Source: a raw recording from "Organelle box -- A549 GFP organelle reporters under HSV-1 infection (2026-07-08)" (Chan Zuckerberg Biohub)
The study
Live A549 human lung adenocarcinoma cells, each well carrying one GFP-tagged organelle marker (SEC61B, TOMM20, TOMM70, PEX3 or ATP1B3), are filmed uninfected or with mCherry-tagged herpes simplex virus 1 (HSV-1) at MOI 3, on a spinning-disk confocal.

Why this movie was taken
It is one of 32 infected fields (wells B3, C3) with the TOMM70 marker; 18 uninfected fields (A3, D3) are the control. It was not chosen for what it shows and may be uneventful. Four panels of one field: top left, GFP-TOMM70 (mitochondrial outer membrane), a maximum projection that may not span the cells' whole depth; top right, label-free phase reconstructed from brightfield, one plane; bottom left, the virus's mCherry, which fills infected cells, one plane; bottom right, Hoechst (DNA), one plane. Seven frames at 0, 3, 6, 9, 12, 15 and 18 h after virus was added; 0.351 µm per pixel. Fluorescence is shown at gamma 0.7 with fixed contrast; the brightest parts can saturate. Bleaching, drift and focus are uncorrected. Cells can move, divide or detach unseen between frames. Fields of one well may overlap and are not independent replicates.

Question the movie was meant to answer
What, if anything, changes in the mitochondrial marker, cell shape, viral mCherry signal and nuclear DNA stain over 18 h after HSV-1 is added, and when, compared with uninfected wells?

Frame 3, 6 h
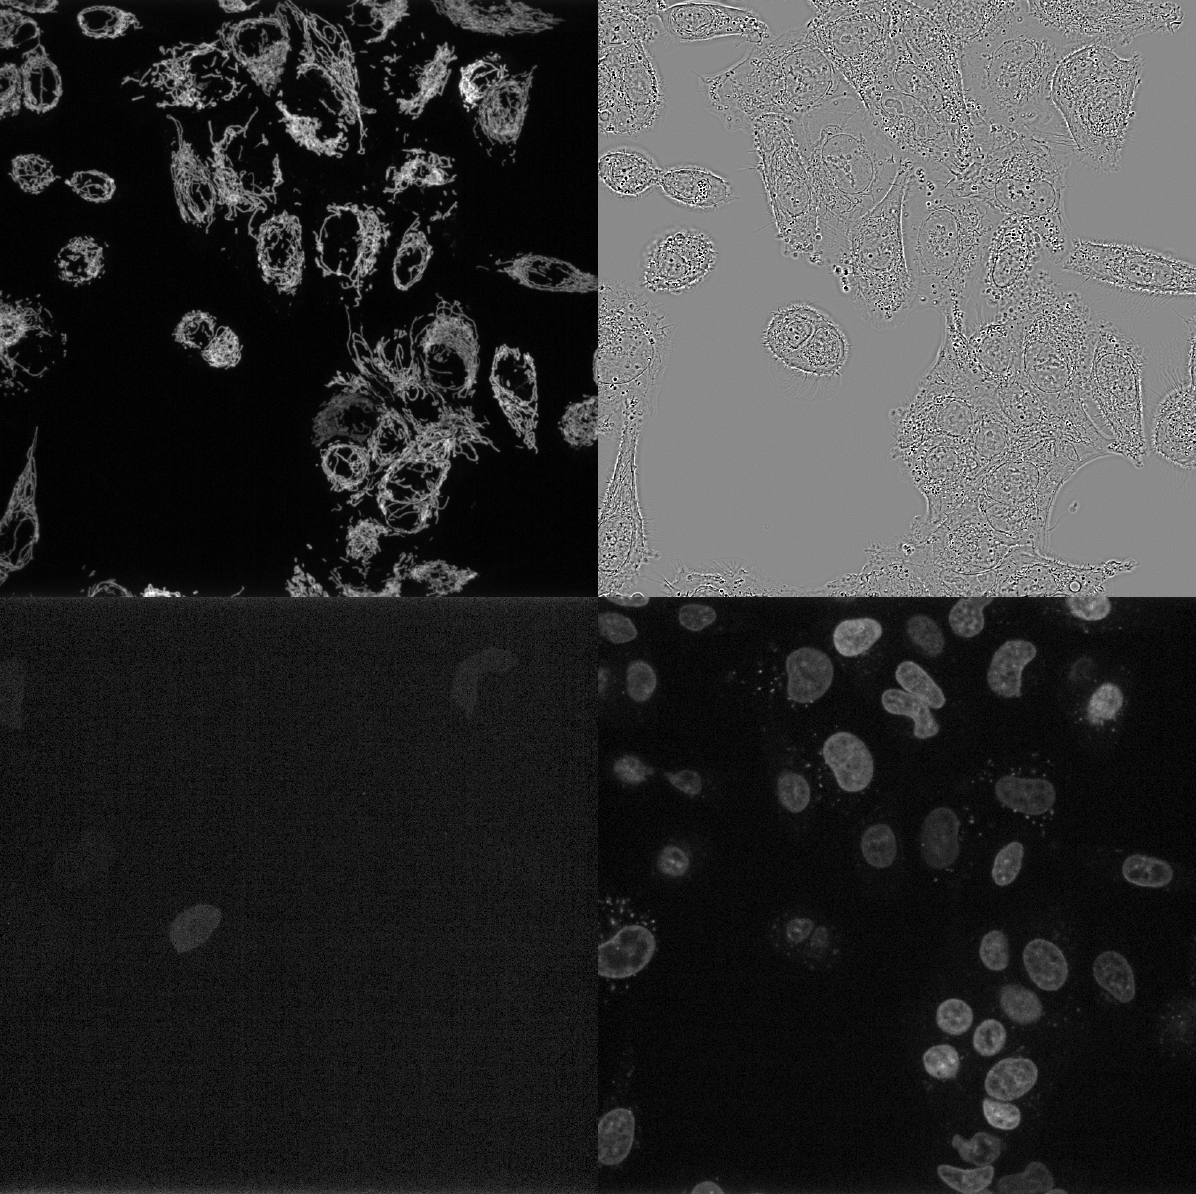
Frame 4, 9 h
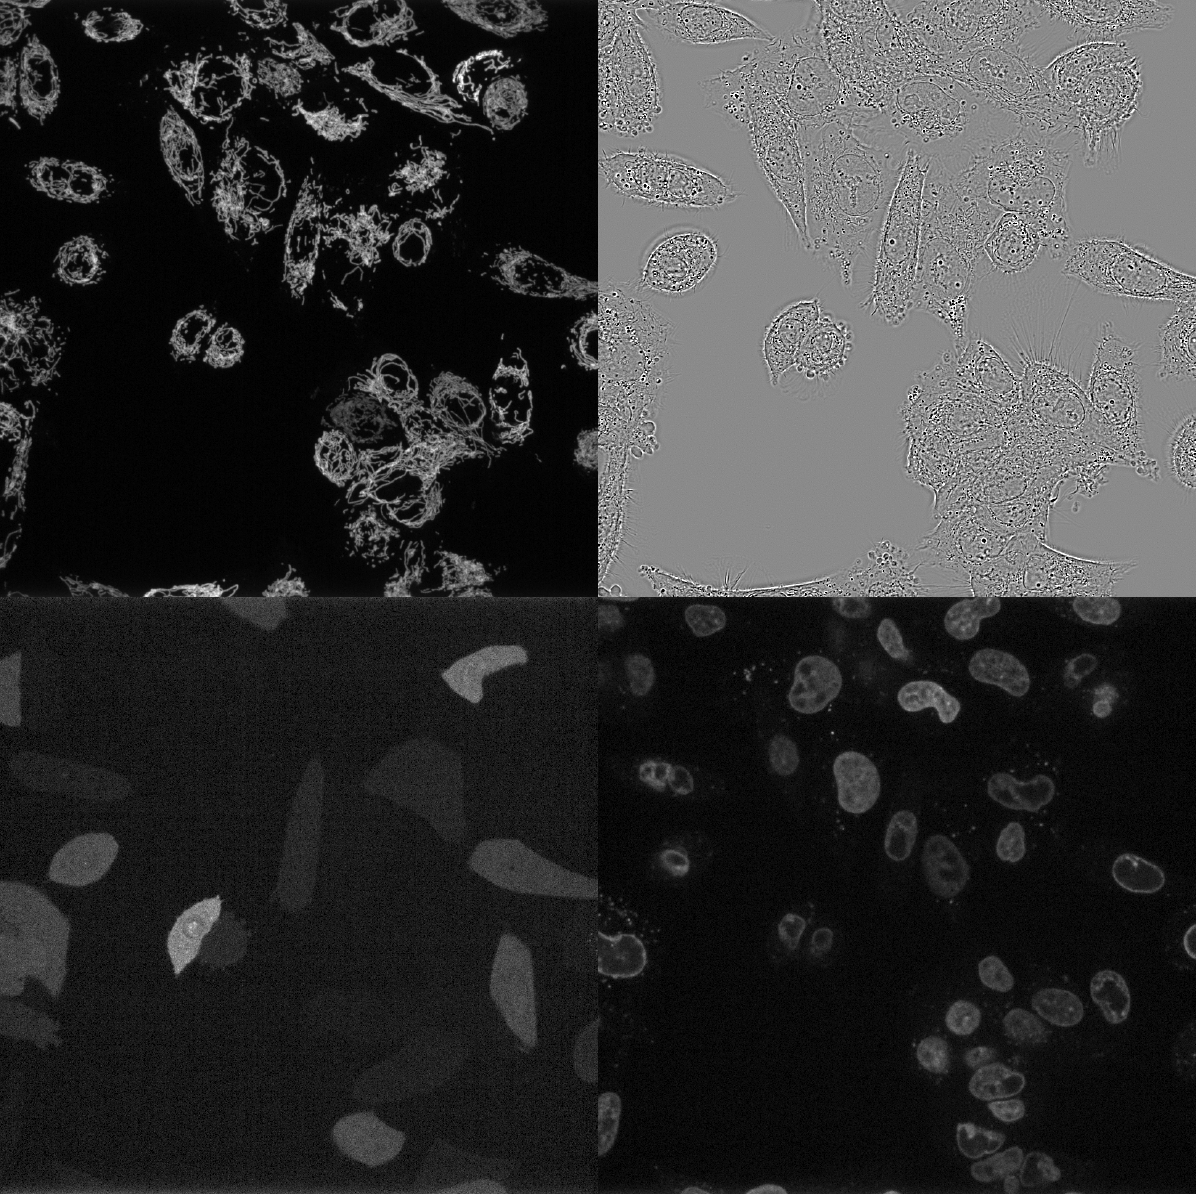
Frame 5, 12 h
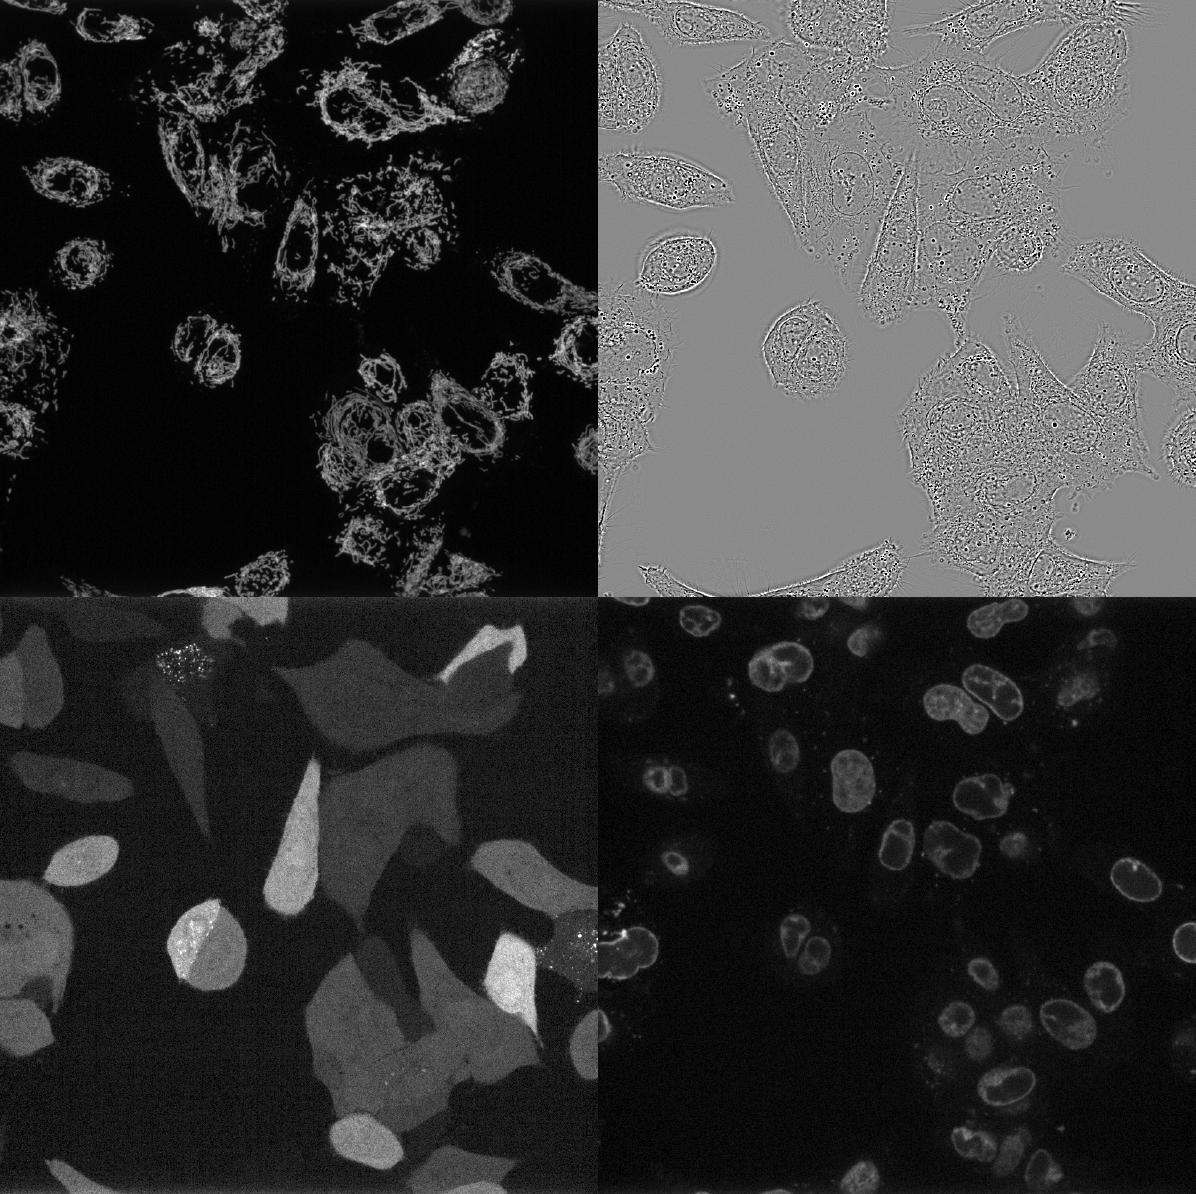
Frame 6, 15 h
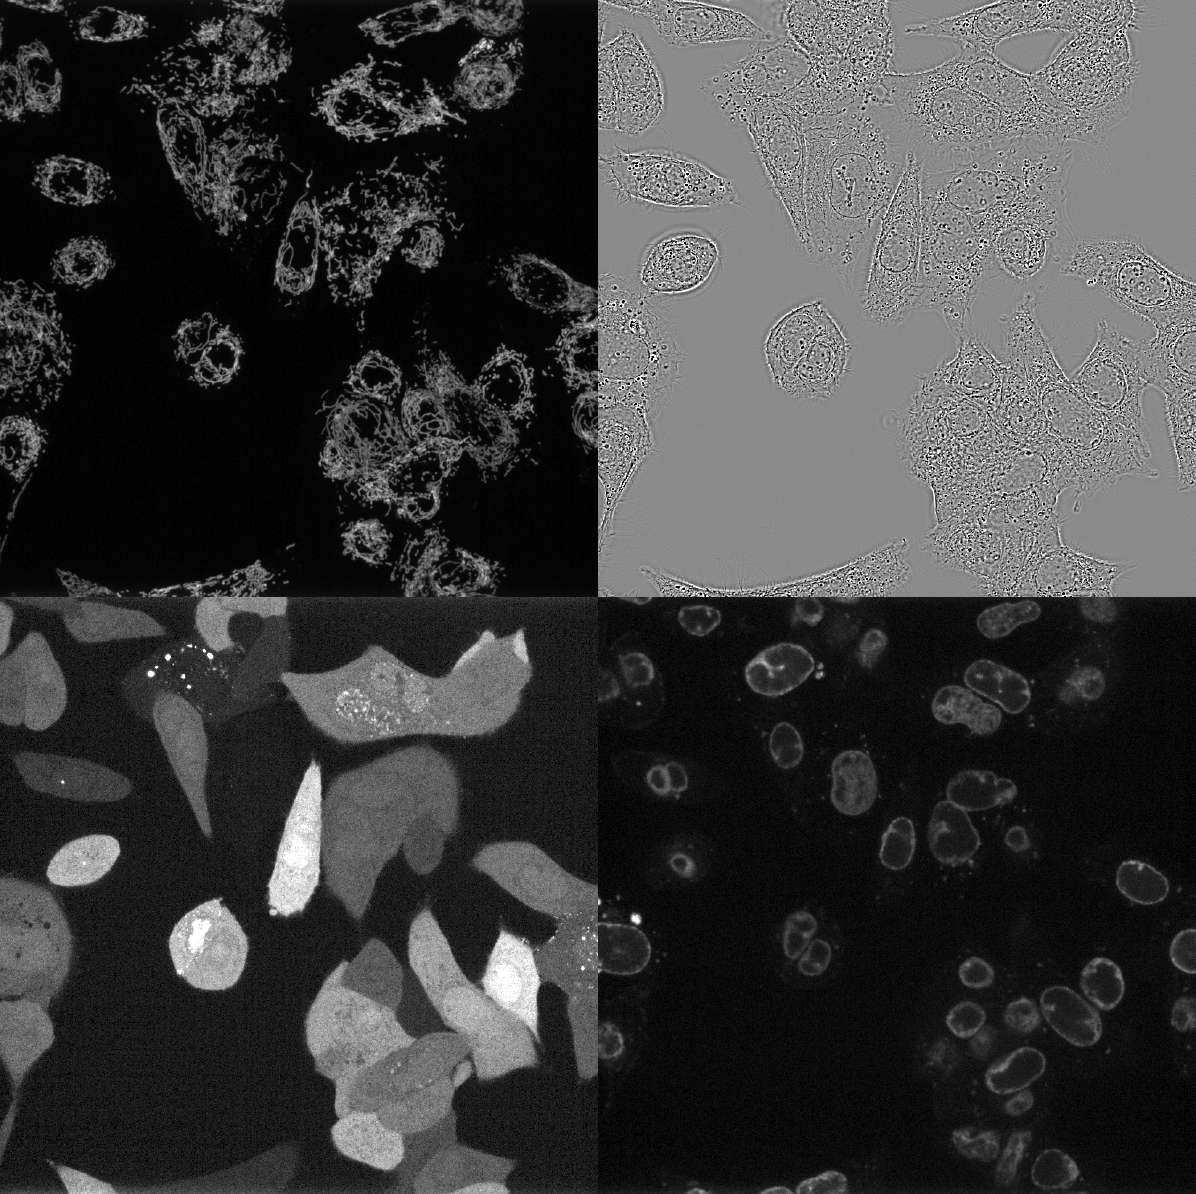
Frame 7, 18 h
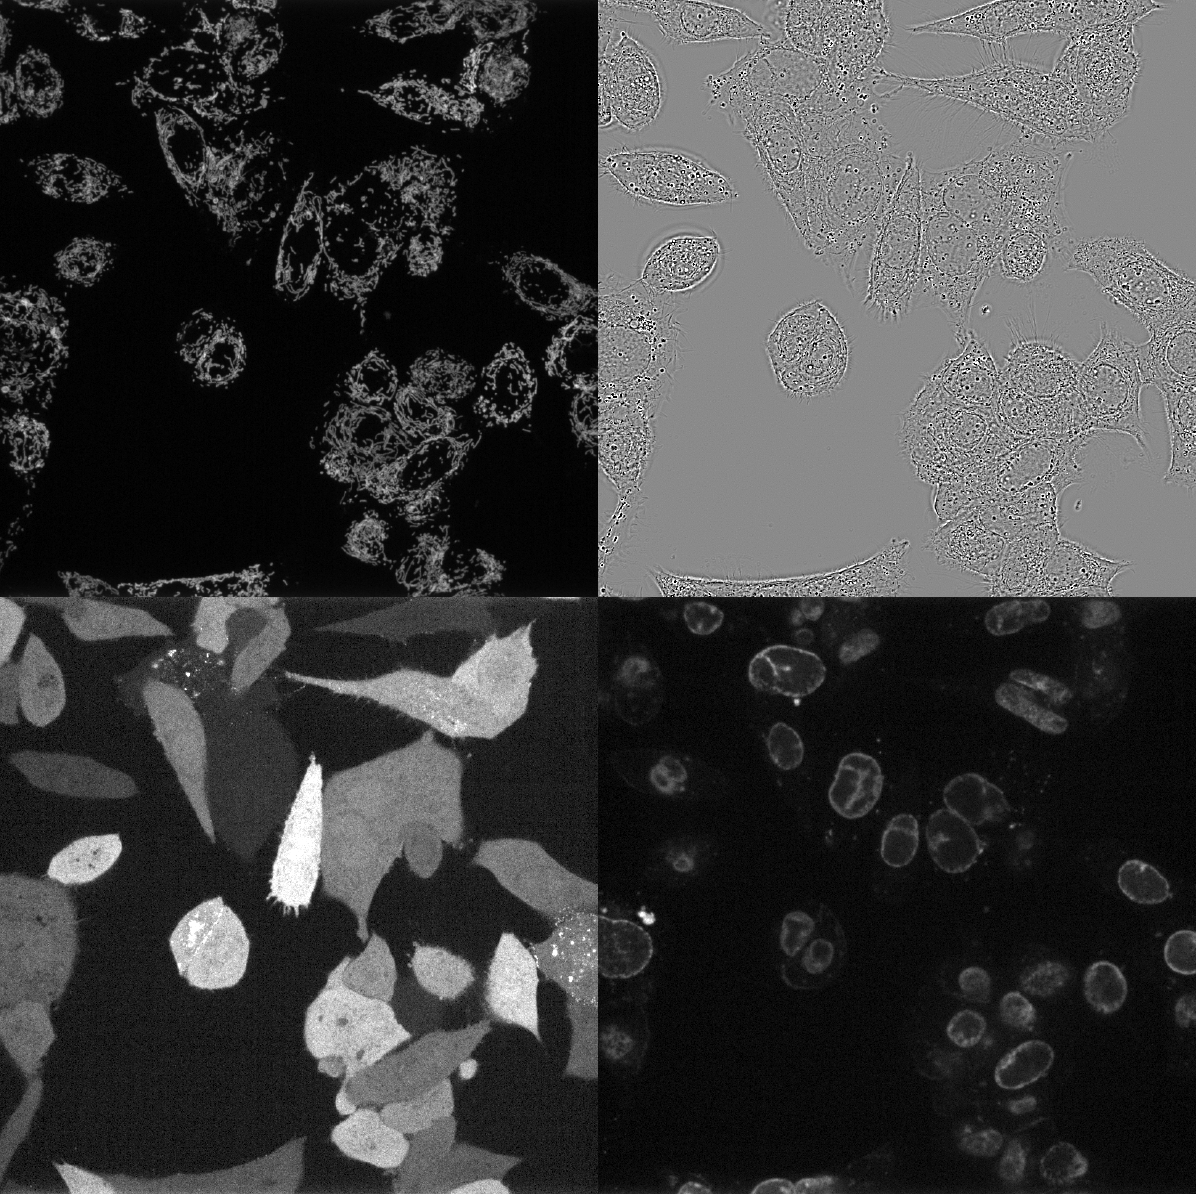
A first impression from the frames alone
Intranuclear mCherry puncta dominate a cell with almost no diffuse reporter, and they change size in both directions. Seen: many fine puncta inside the Hoechst rim at 12 h, fewer large spots at 15 h, then smaller and more numerous spots at 18 h, with diffuse signal low throughout. Much brighter neighbours lack such spots. Inference: this cell partitions the tagged protein differently, perhaps through a high ratio of assembly partners to reporter, aggregation of a poorly folding tag, or a distinct viral genome or variant. The non-monotonic sizes argue against simple coarsening, though a single plane may sample different spots.

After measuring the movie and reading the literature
Viral red dots cluster inside infected nuclei
In one dim herpes-infected lung cell the red viral marker gathers into dots inside the nucleus that brighten and become fewer between 12 and 15 h and are dimmer at 18 h, and dots also occur in some nuclei of every other infected field checked.

What cannot be settled comes first. The movie has one mCherry plane every 3 h, the record does not name the tagged protein, and there is no z-stack, bleaching or co-stain. The cause of the spots, and whether they dissolve, are untested.

What is seen: one dim nucleus has no spots at 9 h, about 30 at 12 h, 12-22 brighter ones at 15 h and 11-28 dimmer ones at 18 h, depending on threshold. They lie inside the Hoechst outline, at 12 h in chromatin-poor nucleoplasm. They hold about 0.4 of the in-plane nuclear mCherry at 12 and 15 h and about 0.2 at 18 h, while diffuse signal stays far below the field median but roughly doubles.

The claimed change in size fails in part. By eye the 15 h spots are larger, but half-maximum area does not show it (median 12 then 11 px), perhaps because touching spots merge at 12 h. The 18 h spots are not shown to be smaller, and their greater number depends on threshold. An apparent match of 15 and 18 h positions (P=0.001) fell to P=0.12 once depth was matched. Blurring the 15 h image does not reproduce 18 h, but a shift of plane could.

The cell is not unique. Spots occur in all 3 other infected fields opened, over both wells, and in neither of 2 uninfected fields. Automatic links give a rise in spot total from 12 to 15 h in 19 of 24 spot-bearing nuclei; from 15 to 18 h it falls in 12 of 25, is flat in 7 and rises in 6. Hoechst contrast also falls in most of these nuclei, though not in the target, and does not predict the change. High spot share at low diffuse signal recurs in two of the three fields, yet most dim nuclei have no spots and bright nuclei often do. 'Brighter neighbours lack spots' is therefore wrong as a rule.

The simplest reading (inference) is that a viral mCherry product aggregates or assembles in a minority of nuclei, seen best where diffuse product is scarce. A variant virus is not needed. Nuclear aggregates of tagged VP26 are known, varying with tag, cell type and stage. Chaperone-rich domains are another possible home, and infection promotes nuclear condensate growth. Saturation, display at gamma 0.7 and one-plane sampling could produce the apparent size changes, but not the presence of spots in infected fields only; mCherry is not projected or averaged over time. What might be new, reversible loss of foci, is unproven. Nuclear stacks every few minutes with a known tag would decide it.

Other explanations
1. Single-plane sampling or focus makes the 15 to 18 h change: about 45% for that step, not excluded. For: one plane; Hoechst contrast is lower at 18 h in most of the 25 linked nuclei. Against: in the target it rises (ratio 1.22); across nuclei the change in spots does not follow it (rho 0.17, P=0.42); blurring the 15 h image gives fewer spots with wider median area, unlike 18 h. A plane shift was not simulated and cannot be. It does not explain the spots' existence.
2. Endosomes or lysosomes over the nucleus: about 8%. Against: at 12 h 97% of spots lie over 3 px inside the outline and surrounding cytoplasm lacks them. For: some other cells have cytoplasmic spots; no z-stack.
3. Misfolded reporter in chaperone-rich nuclear domains: about 20%, within the aggregation idea; untested, no stain.
4. A distinct viral genome or variant in this cell: about 5%. Foci recur in nuclei of four fields; nothing genotypes the virus.
5. Low diffuse signal alone is sufficient: rejected. With diffuse 14-40 only 4 of 39 nuclei at 12 h and 3 of 17 at 15 h have 5 or more spots; above 90, 19 of 55 at 15 h.
6. Bleed-through, noise or display: rejected for existence (controls empty). Saturation does affect the size and intensity values. Bleaching is unlikely as diffuse mCherry rises in the target.

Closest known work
PMC3432071 (opened, passages only), nearest: fluorescent VP26 forms nuclear aggregates in HSV-1 infection, depending on tag, cell type and stage, often without capsids. Same: stage-dependent nuclear fluorescent foci. Differs: known capsid fusion; our tag is unknown and fills cells; no tracked loss of foci in the passages read. Left as new: only a possible decline of foci in some living nuclei, not secured here.
PMC2752995 (opened, passages): chaperone-enriched nuclear domains with misfolded protein, formed 2-3 h at MOI 10. Same: nuclear quality-control foci. Differs: host chaperones, earlier.
PMC12262588 (opened, passages): HSV-1 makes the nucleus more fluid, ICP4 promotes growth of synthetic condensates, and replication compartments coalesce. Same: growth of nuclear bodies is expected. Differs: not this reporter, no decline in passages read.
PMC8673650 (not opened, abstract): single-capsid motion as chromatin is marginalised; not large spots.

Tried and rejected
Variant virus unique to this cell (foci recur in every infected field opened). Low diffuse signal as sufficient cause. Noise or bleed-through. Claim that the same large spots persist, dimmer, from 15 to 18 h: suggested by a check but failed a depth-matched null in a check (8 against 12 spots after excluding the neighbour, P=0.12), so withdrawn. Claim that late loss is general: 12 of 25. Low-threshold counts at 18 h included a neighbour's edge and were repeated without it. Six nuclei tracked by eye, some with jumps between adjacent nuclei, were replaced by automatic mutual-nearest links, which can also mislink in syncytia. Very bright nuclei hide spots (threshold scales with diffuse signal, and pixels saturate), so loss is overcounted there. Selection of nuclei with 5 or more spots at either time limits, but does not remove, regression to the mean.

